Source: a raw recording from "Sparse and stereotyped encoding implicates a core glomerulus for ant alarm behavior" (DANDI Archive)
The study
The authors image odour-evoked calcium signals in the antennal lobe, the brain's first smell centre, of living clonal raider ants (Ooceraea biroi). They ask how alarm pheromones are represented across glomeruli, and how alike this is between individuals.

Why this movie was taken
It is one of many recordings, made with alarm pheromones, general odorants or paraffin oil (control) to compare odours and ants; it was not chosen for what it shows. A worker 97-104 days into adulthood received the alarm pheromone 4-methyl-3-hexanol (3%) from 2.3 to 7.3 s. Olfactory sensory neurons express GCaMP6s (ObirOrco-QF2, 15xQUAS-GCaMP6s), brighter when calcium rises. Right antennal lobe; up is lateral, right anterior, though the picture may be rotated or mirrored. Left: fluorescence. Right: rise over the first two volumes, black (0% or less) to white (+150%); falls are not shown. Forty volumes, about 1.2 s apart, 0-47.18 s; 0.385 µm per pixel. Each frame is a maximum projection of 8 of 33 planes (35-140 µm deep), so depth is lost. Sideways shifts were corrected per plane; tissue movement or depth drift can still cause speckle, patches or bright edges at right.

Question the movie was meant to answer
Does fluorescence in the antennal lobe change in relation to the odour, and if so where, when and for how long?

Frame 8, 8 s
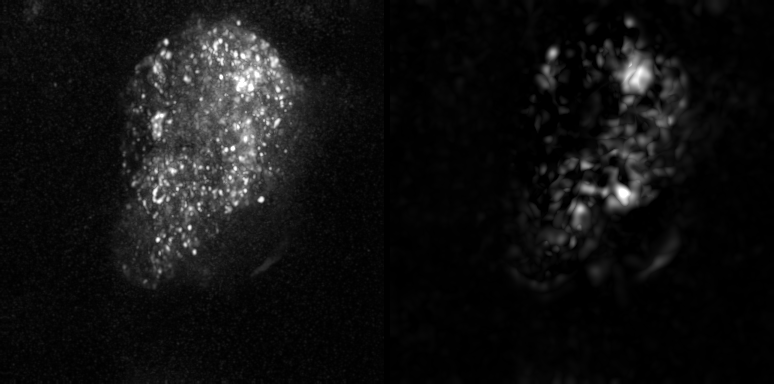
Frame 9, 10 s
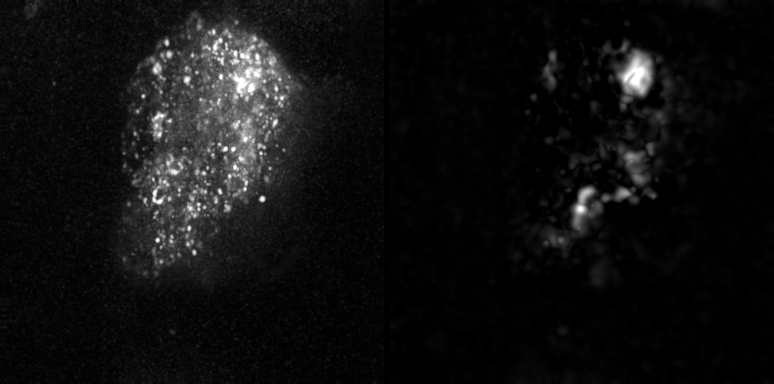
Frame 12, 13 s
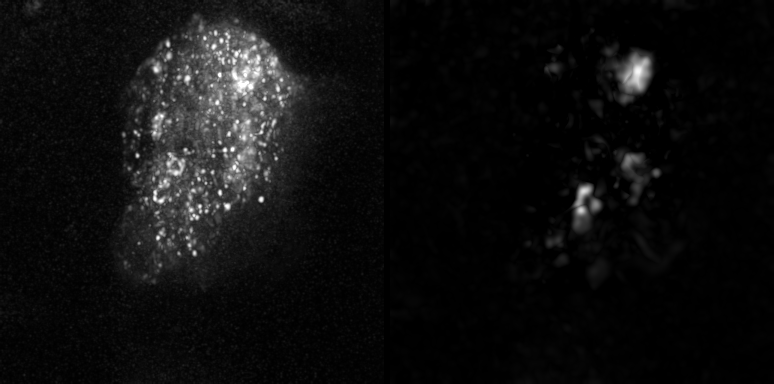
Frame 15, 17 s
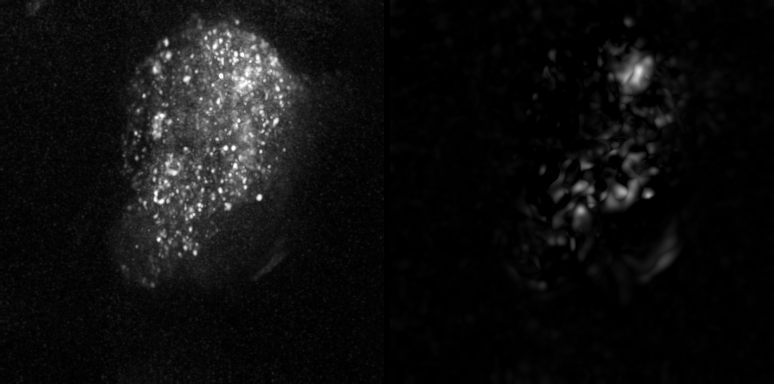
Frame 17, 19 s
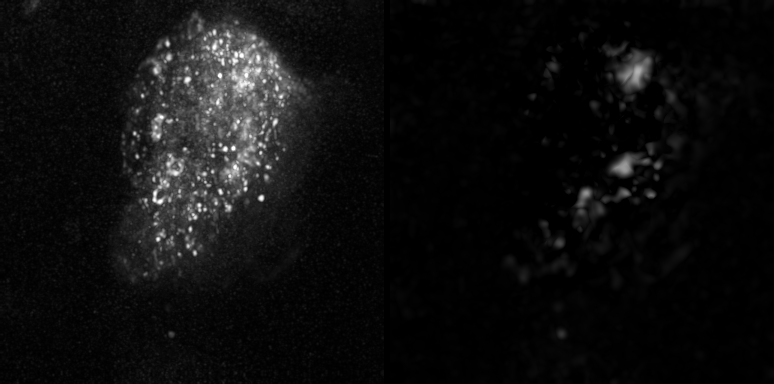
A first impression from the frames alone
Sensory input switches on in one volume after the odour's nominal end and takes about 20 s to fade. Frames: the patch is only a faint even rise at 7 s, strong at 8 s, peaks near 10-11 s, is about half peak at 19-20 s and still a weak core at 27 s, in a fixed place while mosaics around it come and go. Established: GCaMP6s decays over seconds and lingering odour prolongs firing. Inference: late odour arrival explains the onset best, but the tail seems long for indicator decay alone, so lingering odorant or persistent firing that outlasts the alarm odour is possible. A true off-response is less likely because other recordings with this odour rise at 6-7 s.

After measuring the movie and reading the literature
Ordinary delayed smell response with a slow fade
One spot in an ant's smell centre lights up around the end of an alarm-scent puff and takes about 20 seconds to fade; a second trial in the same ant and single trials in two other ants peaked at the same time, and delayed and lingering odour with a slow calcium sensor is the likeliest but unmeasured explanation.

Several decisive tests could not be run: nobody measured the odour at the antenna or the sensor's decay in ants, no oil movie of this ant was available, and only projections, not single planes, could be examined.

In this ant, one glomerulus-sized patch at the lateral-anterior side of the antennal lobe does respond to 4-methyl-3-hexanol. Its fluorescence relative to its surroundings is flat at 7.3 s, up by 25-35% at 8.5 s, and peaks at about 10-12 s, against a pre-odour scatter below 2%. It falls to half in 7-10 s, depending on the measure, and to a tenth in about 18 s. The precise onset is unsafe, because the whole lobe moves at 7 s. The right panel, showing the largest rise among planes, exaggerates weak changes, but the patch is also in the left panel and in a second trial.

All 4 hexanol movies, from 3 ants, have their strongest patch peaking at 9.7 s; the same ant's repeat matches closely (r = 0.985). The patch is absent from the one oil movie, from another ant, and from this ant's ketone movie, which moves a great deal.

The 'after the odour' timing is weak. The record says the odour starts after 3 s and lasts 5 s, so it may end near 8 s. Three of 4 movies are already rising in frame 7, one of them in frame 6. The laboratory's follow-up treats frames 1-5 as baseline and 9-14 as peak (PMC11265976). Late odour arrival is the natural reading; an off-response is unlikely but not excluded by timing at 1.2 s per volume.

The tail is open. If the sensor's half-time is 1-3.5 s, an assumption, some drive remains at 17 s in both trials of this ant. Lingering odorant could supply it. A shared decay across glomeruli would have favoured that, but it is clear in only 1 of 4 movies; in this recording the patch outlasts all five other spots measured. Unequal sensitivity to a fading odour, noise and movement could explain this, as could persistent activity.

Prolonged sensory-axon calcium is already described in flies (PMC5960692; compare PMC6581506). The source paper was not openly available; by its caption, the follow-up's Figure 3C includes its time courses for other alarm odours. What is seen is a sound delayed response with a slow fade; its cause is untested, and only the numbers for this odour are new.

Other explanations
1) Persistent firing or presynaptic calcium outlasting the odour (about 15% as a material contributor): for, residual drive after deconvolution, unequal tails between glomeruli in 3 of 4 movies, prolonged ORN-axon responses in flies (PMC5960692); against, nothing that requires it, no odour measurement, assumed kinetics. 2) True off-response (about 5%): for, clear rise in main only after the 7.3 s stamp; in 3 of 4 movies frame 6 is not clearly above noise in the left panel, and frame 7 may straddle the pulse end; against, 1 of 4 (rec_16003419) rises at 6.0 s (left panel +15-16%, SD 2.3-2.7%), the other two are rising in frame 7, and the record allows an end near 8 s. 3) Movement, depth drift or projection making the patch (about 2%): for, a real transient at frame 7, and a largest-dF/F-over-planes display is biased upward; against, the patch recurs in place in the same ant, is sustained, and appears in the left panel too. Depth was not tracked. 4) Bleaching or display scaling: rejected; ring falls about 10% while patch rises. 5) Longer decay in other ants: half-decay 15-17 s in dF/F versus 8-11 s in this ant; 1 trial each, homology, amplitude and clipping differ, so cannot tell.

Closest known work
Nearest: PMC11265976 (opened): same species, indicator, laboratory; same late peak window, glomerular time courses, and a slower decline in PG_b to 3-hexanone in old versus young ants; differs in ages and odours, 4-methyl-3-hexanol appears only in its reagent table. PMC5960692 (opened): Drosophila ORN axons, classed as on, off and prolonged, with PID-checked pulses; fly, other sensors, 10 s pulses, not alarm pheromone. PMC6581506 (opened): fly ORN terminal calcium is sustained unlike antennal firing; concerns ongoing stimulation. PMC9941220 (not opened; search opening only): clonal raider ant alarm pheromone and behaviour. Left as new: only the numbers for this odour in these recordings; no new kind of response.

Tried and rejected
Movement artefact: rejected for the patch, accepted for the 7 s mosaic. Saturation: peak frames only. My earlier argument that a shared tail proves a common odour tail: withdrawn; with fixed ring-subtracted ROIs it holds in the repeat but not in the other 3 hexanol movies. My earlier statement that the other ants rise well within the pulse: narrowed to 1 of 2 at 6.0 s. The same-ant ketone movie: negative at this patch, but its own strongest spot fluctuates with movement to 47 s, so no decay was taken from it. Exponential fits in the two other ants were unstable and not used. Left-panel changes in oil lay at the lower lobe edge and were not glomerulus-like.

